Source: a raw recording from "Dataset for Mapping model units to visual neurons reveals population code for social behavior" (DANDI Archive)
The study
The authors ask how the types of lobula columnar (LC) neurons, which carry visual signals from the optic lobe to the central brain, together encode the sight of a female and guide male Drosophila courtship. They combine silencing of LC types, a neural network model and calcium imaging.

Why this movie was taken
It is one of many recordings made to measure visual responses in five LC types (LC6, LC11, LC12, LC15, LC17). A 4-7 day old male was head-fixed on an air-supported ball, with a screen on his right showing moving spots and an animated female that changed size, position and rotation. The field contains an optic glomerulus (massed axon terminals of one LC type, not named) in the right hemisphere. Left: GCaMP6f fluorescence, brighter when calcium rises. Right: smoothed rise above each pixel's 25th percentile in the clip, black to white. Single-plane two-photon imaging; 200 frames, 0.3 s apart (each averages 15 raw frames), 0-59.7 s of an excerpt from a longer session. Sideways motion was corrected; depth motion and bleaching were not. Speckle is photon noise. Stimulus times and scale are not recorded; the picture may be rotated or mirrored. The clip was not chosen for its content and may be uneventful.

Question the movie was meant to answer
Does calcium in the LC axon terminals change during the visual session, and if so when, where and how strongly?

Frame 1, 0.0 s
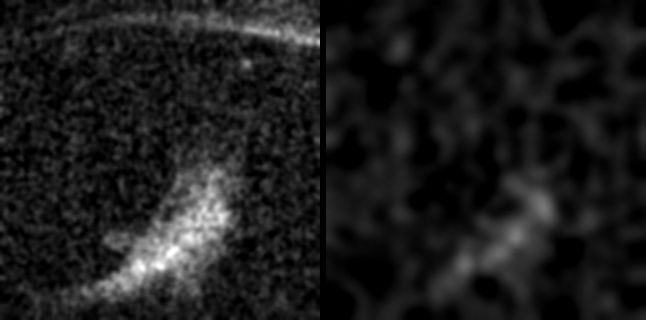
The glowing wedge is an optic glomerulus, where the axons of one lobula columnar (LC) type converge and synapse onto central-brain neurons. Each LC cell spreads dendrites over a small patch of the lobula, so it samples a small part of the visual scene; known work shows that many of these axons intermingle in the glomerulus, largely discarding retinotopic order and reporting features such as a small moving object or a looming shape. When a suitable target crosses their receptive fields, the cells depolarise, voltage-gated channels admit calcium into the terminals, and transmitter is released. GCaMP6f reports that calcium, pooled over many terminals, so the session asks which moments of spot or female motion drive this output.

At this moment the terminals are probably near rest or mildly active. The glomerulus stands out clearly by its fluorescence, but that mixes indicator abundance with calcium. More telling, the rise above each pixel's own low level is weak and patchy, though it follows the glomerulus's long axis and exceeds most of the surrounding neuropil. The narrowing end may be where the axon bundle joins, and the thin arc far from it is probably the brain's surface or sheath. One frame cannot separate a fading response from ongoing fluctuation.

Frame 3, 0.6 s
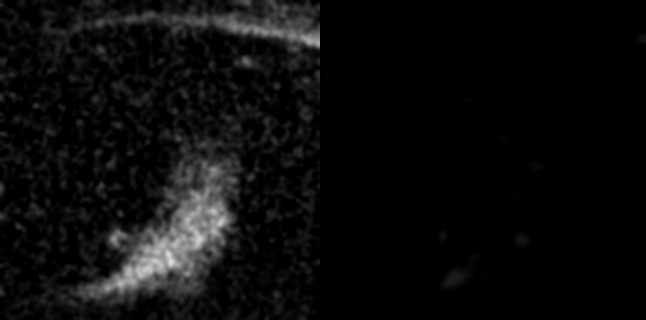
The LC terminals lose a weak calcium rise and settle toward rest. At 0.0 s the glomerulus, measured above the tissue around it, stood about 15% over its usual level; by 0.3 s the excess had fallen to about 6%, leaving faint patches, while the surroundings did not change. A more than halved signal in 0.3 s is plausible for GCaMP6f: in fly visual neurons a related fast indicator, jGCaMP7f, loses half its response in about 0.28 s [PMC10060165]. So these terminals were probably clearing calcium from a small volley that began before the clip, although one or two frames this close to the noise cannot prove it.

The abrupt drop by 0.6 s is different: tissue outside the glomerulus dims at the same time, which LC terminals cannot cause. Stray light reaching the detector, perhaps from the screen, is a likelier explanation, and it hides how much of the small glomerular excess remains. No new response has appeared yet.

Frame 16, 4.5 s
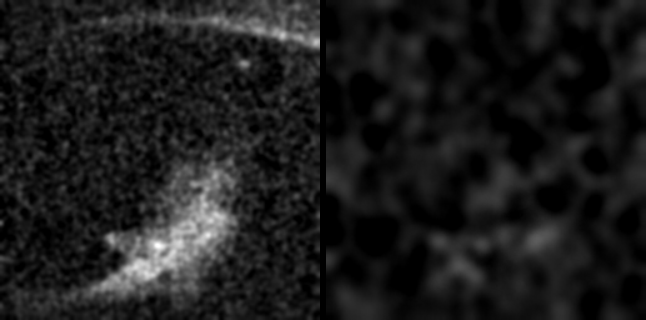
The LC terminals produce a substantial calcium transient, the first well clear of noise. It begins between 0.9 and 1.2 s, while the whole field is at its darkest, and within that dark spell the glomerulus gains about a quarter of its resting fluorescence in one frame. Calcium rises in a strand along the long axis with a side spur, shrinks to one patch near the middle by 1.8 s, and is back to its 0.9 s level by 2.4 s. The surface sheath and other unlabelled tissue do not brighten with it, so neither stray light nor a general change in detection can explain it. The rise above baseline greatly understates its size, because the lost background pulled every part of the field below its usual floor. The strand is probably a subset of axons that fired together for about a second, though a depth shift cannot be fully excluded.

Background returns across the field from 2.7 to 3.0 s. If it is screen light, the screen may have changed shortly before the transient, but nothing here reports that. A smaller excess of about 10% appears at 3.9 s against ordinary background and dwindles through 4.5 s, so a further weak volley is possible.

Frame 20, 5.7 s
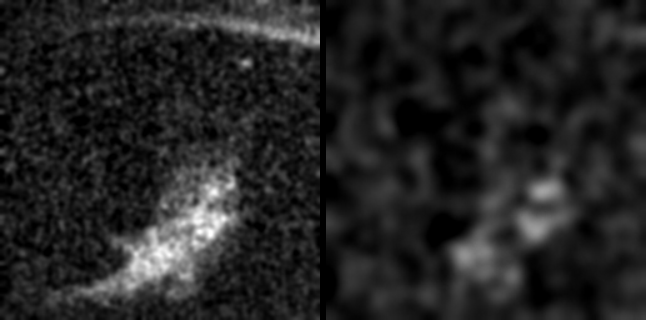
The LC terminals begin a new calcium rise, better separated from noise than the one at 3.9 s. Through 4.8 and 5.1 s the glomerulus is near its resting level. At 5.4 s calcium climbs to about 15% above rest, most in two parts, one in the broad half and one closer to the narrowing end, while the surrounding tissue stays dark. At 5.7 s both parts look stronger, but the surroundings have brightened by a similar amount, so calcium is holding rather than still climbing.

A rise completed within 0.3 s and held for another 0.3 s fits GCaMP6f following a short volley of spikes as calcium enters through presynaptic channels, probably driven by something moving on the screen. Activity in separate parts suggests that several groups of axons fire together, but noise could break up a more uniform response. The tapering, presumed axon bundle does not change at 5.4 s, as expected if calcium enters mainly at terminals. The glomerulus keeps nearly the same outline, making a depth shift less likely but not excluded.

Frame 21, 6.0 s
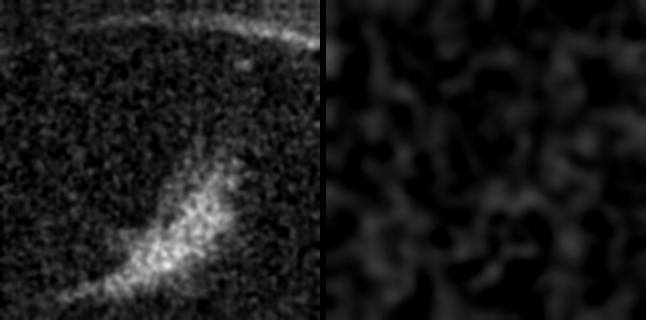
The calcium rise in the LC terminals is brief: both active parts of the glomerulus fall back to roughly the level of the surrounding tissue within one 0.3 s frame. If the signal was calcium, the axons stopped firing and buffering and extrusion cleared the terminals. About 40% of the rise might be expected to remain if GCaMP6f decays like related fast indicators in fly visual neurons, with a half-decay near 0.28 s [PMC10060165]; here almost none is left, but the expected remainder is only about two noise steps, so the difference is not decisive.

The glomerulus looks smoother and slimmer, partly because its active spots have gone. The surface sheath and the small spot beside it change little, which gives no clear sign of a depth shift, though a slight one could have hastened the loss. A volley at 5.4–5.7 s therefore remains the better reading: the rise lasted two frames, kept to the same two places, and came without a comparable rise in unlabelled tissue.

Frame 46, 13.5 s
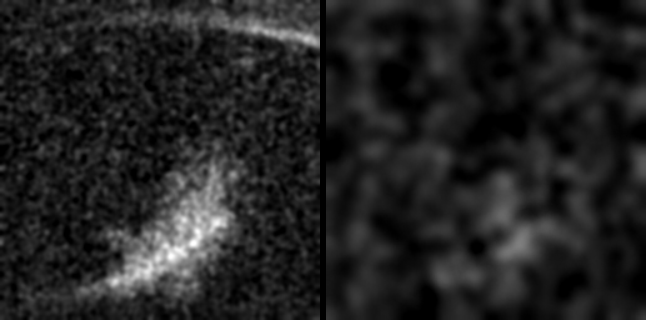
The LC terminals stay close to rest for about five seconds and then show two weak calcium rises. From 6.3 to 11.1 s the glomerulus holds only scattered patches no stronger than the surrounding tissue, suggesting little sustained drive. At 11.4 and 11.7 s it stands about 8% above rest, in patches along its long axis from the broad half to the narrowing end, while the tissue around stays dark; by 12.0 s the excess is nearly gone. Two successive raised frames make a small volley possible, although each is only two to three times the frame-to-frame noise.

A second rise appears by 13.5 s, in connected patches through the middle of the glomerulus, strongest along one flank and weaker toward the narrowing end. Background has also risen across the field, but the glomerulus exceeds it by about 10% of its resting fluorescence. The excess could reflect firing in a subset of LC axons as something crosses their receptive fields, or a slight movement that sharpens that flank.

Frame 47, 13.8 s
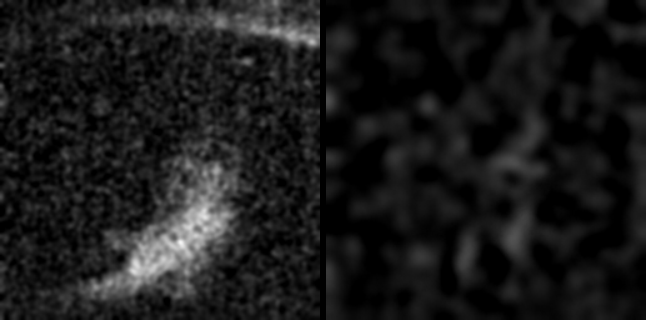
The LC terminals lose the weak rise of 13.5 s. The connected patches along the flank fade within one frame, leaving three faint strands: one in the middle of the glomerulus, one along its opposite flank near the narrowing end, and one in the broad end. The surrounding tissue dims too, so shared background light accounts for part of the apparent loss.

Measured above that background, the glomerulus falls from about 10% to 4% over rest, which is what GCaMP6f would do if a brief volley had ended and calcium was clearing. The fall therefore does not count against firing at 13.5 s, but a single raised frame near the noise makes that volley only possible. One flank weakens as the other gains, which could be noise, a change in which axons fire, or a small movement of the brain through the imaging plane. A longer drive, such as a preferred target staying in view, would have kept calcium up.

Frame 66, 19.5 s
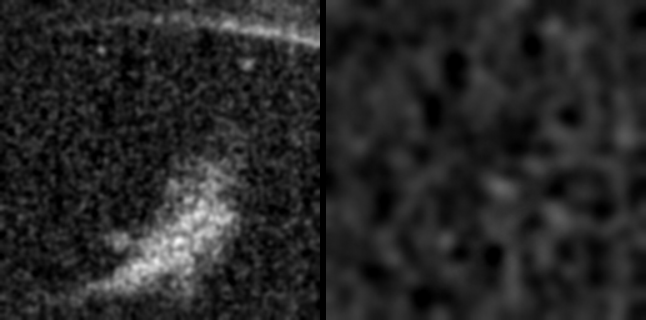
The LC terminals show no convincing calcium response over these six seconds; they seem to stay near rest. The strands left at 13.8 s thin out and are nearly gone by 15.6 s, as a small residue of calcium or noise would be. The whole field then brightens at 16.8 s, darkens by 17.7 s and brightens again at 19.5 s. Because tissue without LC axons takes part equally, this is probably stray light again, and at 16.8 s the strongest patch lies outside the glomerulus.

At 19.5 s two small patches slightly exceed that background, one on each flank of the broad end. A few co-active axons could produce them, but so could slight movement, which shows most at edges. I earlier judged glomerular patches against dark tissue, which was too generous: photon noise is larger where resting fluorescence is high. Either the screen offers little that this LC type prefers, or its responses are too weak to detect here.

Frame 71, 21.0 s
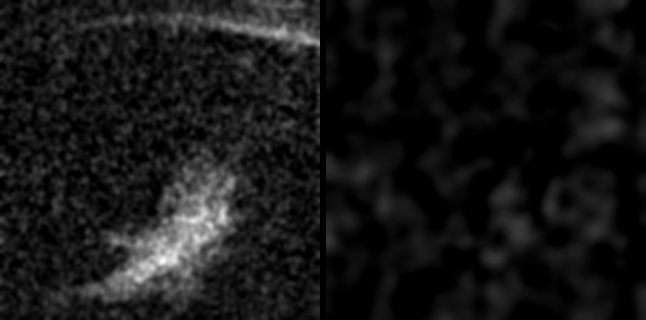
The LC terminals stay near rest, and the two small patches at 19.5 s do not develop into a response. The one on the inner flank is gone by 19.8 s, and the other leaves only a faint trace. Slightly raised spots then appear in a different part of the glomerulus almost every frame: mid-glomerulus at 20.1 s, the outer flank at 20.7 s, and scattered through the middle at 21.0 s. Calcium in a firing group of axons should rise and then decay in the same place over a few frames, so this hopping looks more like photon noise or slight movement than a volley of spikes.

The 21.0 s patches stand out partly because the background has dropped across the field, and tissue beyond the glomerulus holds patches just as strong. Isolated spikes in a few axons could still be hidden, but nothing here indicates synchronous drive from the screen.

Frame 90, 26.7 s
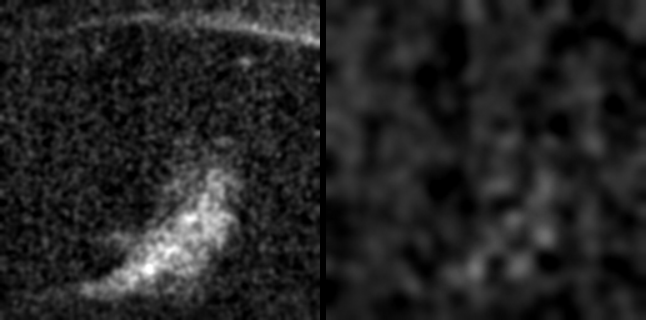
The LC terminals probably fired a brief volley at 21.6–21.9 s. Calcium rises to about 12–13% above rest in a connected strand along the inner part of the glomerulus's long axis, with a weaker patch on the outer flank, and holds for both frames while most surrounding tissue stays dark, so stray light cannot explain it. By 22.2 s most of it has gone, quick but not implausible for GCaMP6f after a small volley, and the faint patches at 22.8 s are too weak to count as a lasting trace. The surface sheath stays where it was, which argues against a large depth shift, though a small one remains possible. The strand may be a subset of axons driven together by a passing target; it differs from the two separate parts active at 5.4–5.7 s, so other axons may have taken part.

From 24.0 to 25.8 s the terminals are back near rest. At 26.7 s patches reappear in the glomerulus, but the whole field has brightened too, so this single frame does not establish a second volley.

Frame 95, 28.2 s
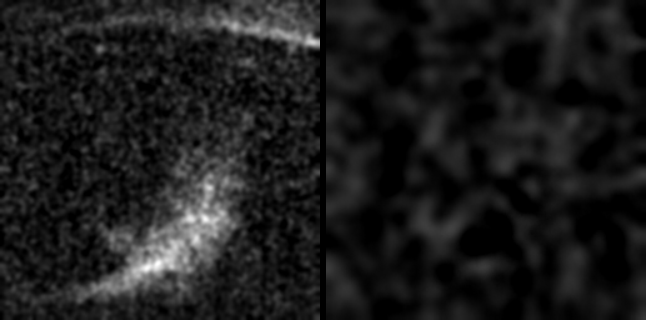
The LC terminals probably did fire a second volley, and the patches at 26.7 s, which I left undecided, now look like its start. By 27.0 s calcium is raised about 13% above rest in a connected band along the glomerulus's long axis, strongest toward the narrowing end. Measured against its surroundings, the rise holds at 12–13% through 27.6 s while the background falls across the field, so stray light cannot account for it. Only a small patch remains at 27.9 s, within the earlier active region, and by 28.2 s the terminals are back near rest.

About a second of elevation suggests spikes arriving over several hundred milliseconds, perhaps as a target crossed several cells' receptive fields; a loss from 13% to 3% in 0.3 s is then quick, but not far from what GCaMP6f decay and noise allow. The strongest part shifts toward the broad end by 27.6 s, but with axons intermingled and noise high, I would not read this as target motion. The sheath brightens a little at 27.6–27.9 s, so slight movement may also contribute.

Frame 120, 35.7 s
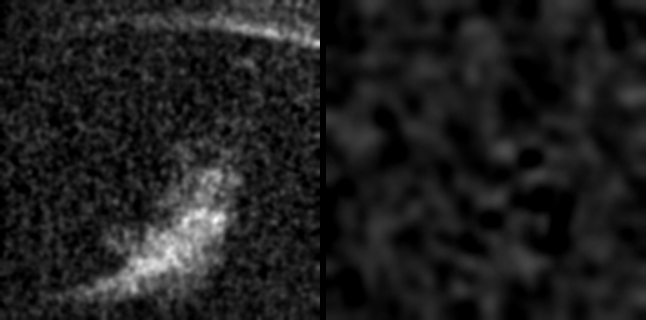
The LC terminals stay near rest over these seven seconds, and the volley around 27 s is not followed by sustained firing. Small patches come and go: at 29.4 s one rises in the broader half of the glomerulus, with a fainter one beside it, and at 34.5 s two lie along the long axis, one mid-glomerulus and one toward the narrowing end. Pooled over the glomerulus, calcium exceeds rest by only about 3% at 29.4 s and about 5% at 34.2–34.8 s, little beyond the noise, so isolated spikes in a few axons are possible but no volley is established.

At 30.6 s the brightening is strongest outside the glomerulus, as expected of background light, and calcium in the terminals is not raised.

By 35.7 s calcium in the glomerulus is no higher than its surroundings. The terminals still hold ample indicator fluorescence, so a large response should have been detectable in these frames.

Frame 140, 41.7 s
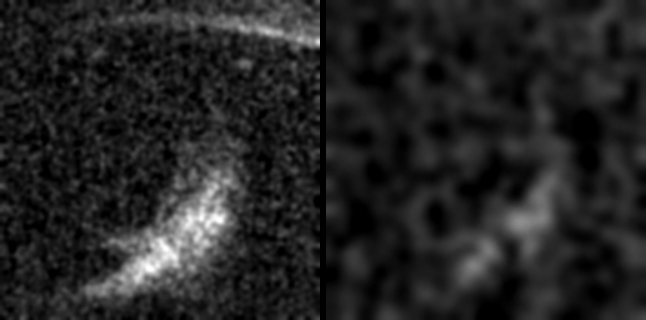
The LC terminals probably begin another volley at 41.7 s, after more than five seconds mostly near rest. From 36.0 to 41.4 s calcium shows only faint specks that change place, with a doubtful excess of 7–8% at 39.9–40.2 s, so nothing suggests sustained drive. At 41.7 s it is raised about 16% above rest in a strand through the broader half and a patch toward the narrowing end, together following the long axis much as the band near 27 s did. The background has also risen, but this excess is what remains after allowing for it, so stray light explains only part of the brightening.

The rise developed within one 0.3 s frame, fast enough for GCaMP6f after a burst of spikes. A group of axons may be firing together as a target crosses their receptive fields. The glomerulus looks sharper in its core, as brighter terminals would make it, while the sheath and small surface spot stay much as they were, so there is no independent sign of movement. In-place decay over the next frames would support a volley.

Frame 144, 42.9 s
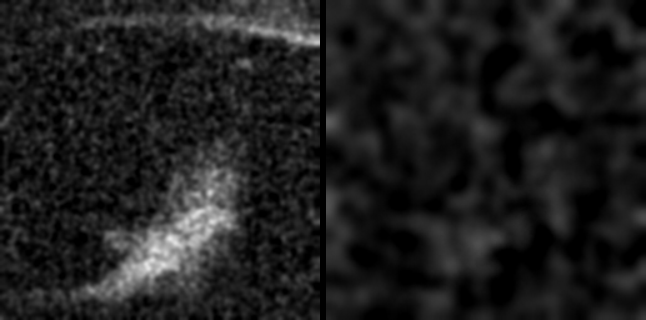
The LC terminals lose most of the rise from 41.7 s within one frame, and by 42.6–42.9 s they are back near rest. Measured above the background, the glomerulus falls from about 16% to 6%, then 5% and 3%, close to the course expected of GCaMP6f clearing after a brief volley. At 42.0 s a faint remnant still follows the long axis, and at 42.3 s a patch in the broad end overlaps the outer part of the earlier strand. The broad-end patch might be a few further spikes, and the earlier fading of the patch toward the narrowing end is within what noise allows.

The glomerulus loses its sharp core, as it would when active terminals dim. The sheath and surface spot show no clear change, so movement is not needed to explain the loss, though a slight depth shift could still alter the pattern. A weak volley at 41.7 s therefore remains probable. The background itself peaks at 42.3 s and falls afterwards, which makes the last dimming look larger than it is.

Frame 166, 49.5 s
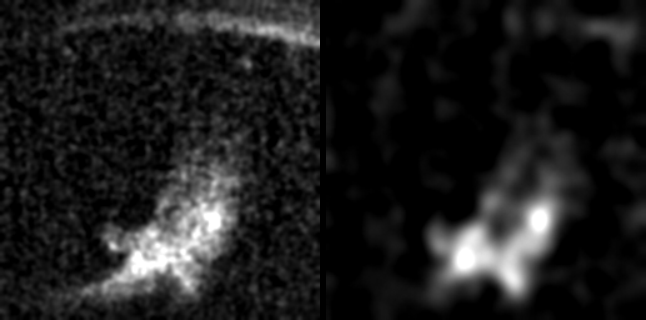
The LC terminals now produce by far the strongest calcium rise of the clip so far, after a smaller volley about four seconds earlier. That first one starts at 45.3 s and reaches 16–18% above rest at 45.6–45.9 s, in a focus toward the narrowing end and an arc along the outer flank, while the background falls; by 46.2 s most of it has cleared. It lasted three frames and kept its two main places, so a modest volley of synchronous firing is likely.

The terminals then rest from 46.8 to 48.6 s. Calcium begins to climb again at 48.9–49.2 s, to about 12%, and by 49.5 s it is about 40% above rest in two foci near those of 45.6–45.9 s, joined by an active bridge with a spur and a weaker side lobe. Surrounding tissue stays dark, so stray light cannot explain it. Many axons probably fired together, opening presynaptic calcium channels and likely releasing transmitter. A preferred visual target is a plausible trigger, but stimulus times are unknown. The far broad end and the presumed axon bundle rise much less, so recruitment or calcium entry is uneven. A faint brightening at the surface hints at slight movement, which could hardly account for the strength.

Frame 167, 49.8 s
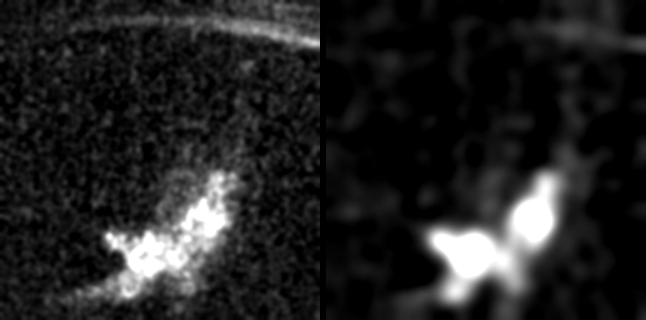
The LC terminals are still loading with calcium, so the volley seen at 49.5 s continues to build. Averaged over the glomerulus, calcium fluorescence reaches at least 60% above rest, a lower limit because the brightest terminals exceed the display's range. Both foci grow in place, the weak side lobe becomes strongly active, and the outer focus gains an extension toward the broad end. GCaMP6f rises within about 100 ms of a spike burst, so growth over successive frames suggests that axons kept firing or more joined. Surrounding tissue stays dark, which again excludes stray light.

The response is not uniform. The spur stops growing, and the far broad end, slightly raised at 49.5 s, is back at its resting fluorescence; beside the intense foci this makes the glomerulus look slimmer and sharper. No part of it falls clearly below rest, and the sheath and small surface spot keep their places, so there is no good evidence that the brain left its plane. A small depth shift could still reshape the pattern, but strong synchronous firing is much the likelier cause.

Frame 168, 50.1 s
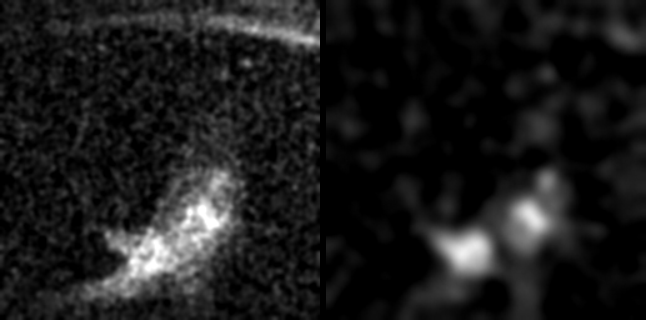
The LC terminals have passed the peak of this volley, and calcium is now falling. Both foci stay where they were but drop largely back within the display's range, while the bridge between them, the spur and the outer part of the side lobe fade sharply. Averaged over the glomerulus, the rise is about 30% above rest, roughly half of the at least 60% at 49.8 s. Firing has probably stopped or slowed sharply, leaving buffering and extrusion to lower calcium. Halving in 0.3 s is ordinary for a fast indicator of this kind: in fly visual neurons, jGCaMP7f has a half-decay near 0.28 s [PMC10060165].

The glomerulus looks fuller again mainly because its foci no longer outshine the rest. The far broad end and the surface structures have hardly changed, so movement is not needed to explain the loss. Both foci decay in place, as calcium in a firing group of axons should, which strengthens the case for real synchronous firing. The two foci outlast the spur and bridge, perhaps because they started from higher calcium or because their axons fired a little longer.

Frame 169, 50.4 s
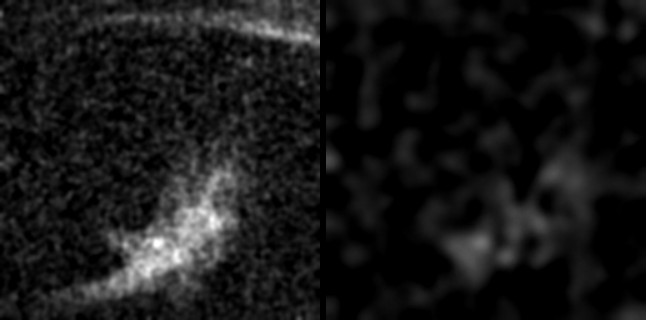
The LC terminals have cleared most of the calcium from this volley, and firing has probably stopped. The focus toward the narrowing end shrinks in place to a weak residue, while the outer focus breaks into fragments barely above the surrounding tissue. Averaged over the glomerulus, the rise is down to about 12% above rest, from 30% at 50.1 s and at least 60% at 49.8 s. The strong response was therefore brief: its first climb is visible at 49.2 s, and it stayed high from 49.5 to 50.1 s.

A loss of half or a little more in each 0.3 s is what GCaMP6f would show once little new calcium enters and buffering and extrusion return the terminals toward rest, so no further cause is needed. The small surface spot and the sheath stay within their usual range, giving no sign of a depth shift large enough to matter. The outer focus looks more broken up than the other, but both are now near the noise, so this need not mean that the two groups of axons stopped at different times.

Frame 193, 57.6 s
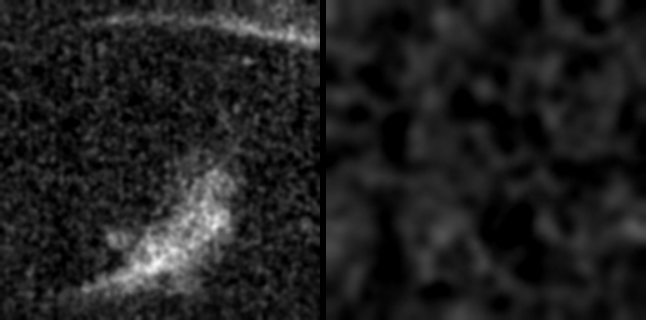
The LC terminals keep a weak calcium excess for about a second after the burst, then return to rest. From 50.7 to 51.3 s the glomerulus stays about 10% above rest, spread along the middle and outer flank, rather than continuing its steep fall; a slow tail of calcium clearance or a few further spikes would do this. It drops to about 1% at 51.6 s, when the outer flank keeps one small patch where the outer focus had been; that patch lingers to 51.9 s and is gone by 52.8 s. A last small rise, 11% at 53.1 s and 8% at 53.4 s, could be another weak volley, since the background has hardly changed at its start. After that, calcium stays within about 3% of rest apart from a doubtful 7% at 56.7–57.0 s, and the field-wide rises at 54.0 and 57.6 s are background.

Resting fluorescence remains ample throughout, so a response like the one at 49.8 s would have been seen. The quiet could mean that no preferred target appeared, or that the inputs adapted after the burst; without stimulus times these cannot be separated.

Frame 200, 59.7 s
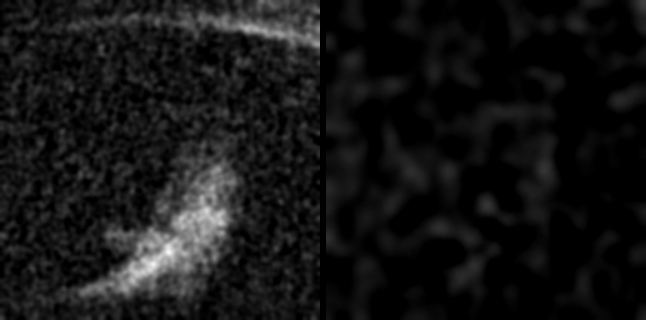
The LC terminals stay near rest to the end of the clip, with at most hints of activity in a few axons. Faint patches appear mid-glomerulus at 57.9 s and again at 59.4 s in a partly overlapping place. Between them, a small speck lies nearer the narrowing end at 58.2 s, with another close by at 58.8 s. Averaged over the glomerulus, calcium never exceeds rest by more than about 2%, within the noise, so isolated spikes are possible but no volley is. Field-wide background again falls and returns independently.

The clip therefore shows one strong calcium rise, at 49.2–50.4 s and concentrated in two foci, and a second, about half as large, at 1.2–2.1 s. Smaller volleys of roughly 12–18% above rest are probable at 5.4–5.7, 21.6–21.9, 26.7–27.6, 41.7 and 45.3–45.9 s. Such intermittent output would suit a feature-selective LC type whose preferred target appears now and then. Without stimulus times, neither that preference nor a visual cause can be established.

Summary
The LC neurons each sample a small part of the visual scene and send axons to this glomerulus, where firing lets calcium into the terminals and drives transmitter release onto central-brain neurons. GCaMP6f pools that calcium over many terminals. For most of the minute the terminals stay near rest, as at 28.2 and 59.7 s, when the glomerulus is no higher than its surroundings despite ample resting fluorescence. Two rises stand clear of noise. One starts at 1.2 s, during a spell when the whole field loses background light, gains about a quarter of the resting fluorescence and decays by 2.4 s. The other climbs from 49.2 s, is high in two foci at 49.5 s, peaks at 49.8 s at no less than 60% above rest, and falls to 30% at 50.1 s and 12% at 50.4 s, an ordinary course for GCaMP6f after many axons fire together; a residue of about 10% lasts to 51.3 s. Weaker volleys of roughly 12–18% are probable at 5.4–5.7, 21.6–21.9, 26.7–27.6, 41.7 and 45.3–45.9 s. Those at 11.4–11.7, 13.5 and 53.1 s are only possible. The clip opens on the end of another weak rise.

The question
The movie answers partly. Calcium does change: the rise at 49.2–50.4 s, against dark surrounding tissue and decaying in place, is convincing, and the one at 1.2–2.1 s nearly so, at about half its size. The large burst centres on one focus toward the narrowing end and another on the outer flank of the broad half, with briefer involvement of the bridge, spur and side lobe and little in the far broad end. Its peak is a lower limit because the display clipped. The weaker volleys are four to six times the frame-to-frame noise, and most last one to four frames. Background light changed independently and does not explain them, and the surface structures show no large movement with them. Without stimulus times, no rise can be tied to a spot or the female.

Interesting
1. The same two foci recur: the patterns at 5.4–5.7 and 45.6–45.9 s resemble that of the large burst far more than quiet frames do, whereas the rises at 1.2 and 21.6 s have other shapes. Particular groups of axons may be recruited together. In LC6, electron microscopy found that axon position in the glomerulus carries a visual-spatial bias despite no obvious retinotopy [PMC7744102], so different target positions could light different parts. Moderately sure of the recurrence, unsure of the cause. Test: volumetric imaging with a calcium-insensitive red marker, presenting targets at different visual positions.

2. The rise at 1.2 s came about half a second after the whole field began to lose background light. If that light came from the screen, the terminals may have answered a darkening or a new stimulus. Low confidence, since one coincidence proves nothing and the source of the light is unknown. Test: align calcium and background with screen events, and repeat with the screen shielded.

3. The side lobe rose at 49.5 s and became strongly active at 49.8 s along with the main body, then fell with it. It may be a branch of the same glomerulus receiving shared drive, though a small depth shift could have strengthened it. Moderate confidence. Test: label single LC axons and image their terminals in both parts across depths.

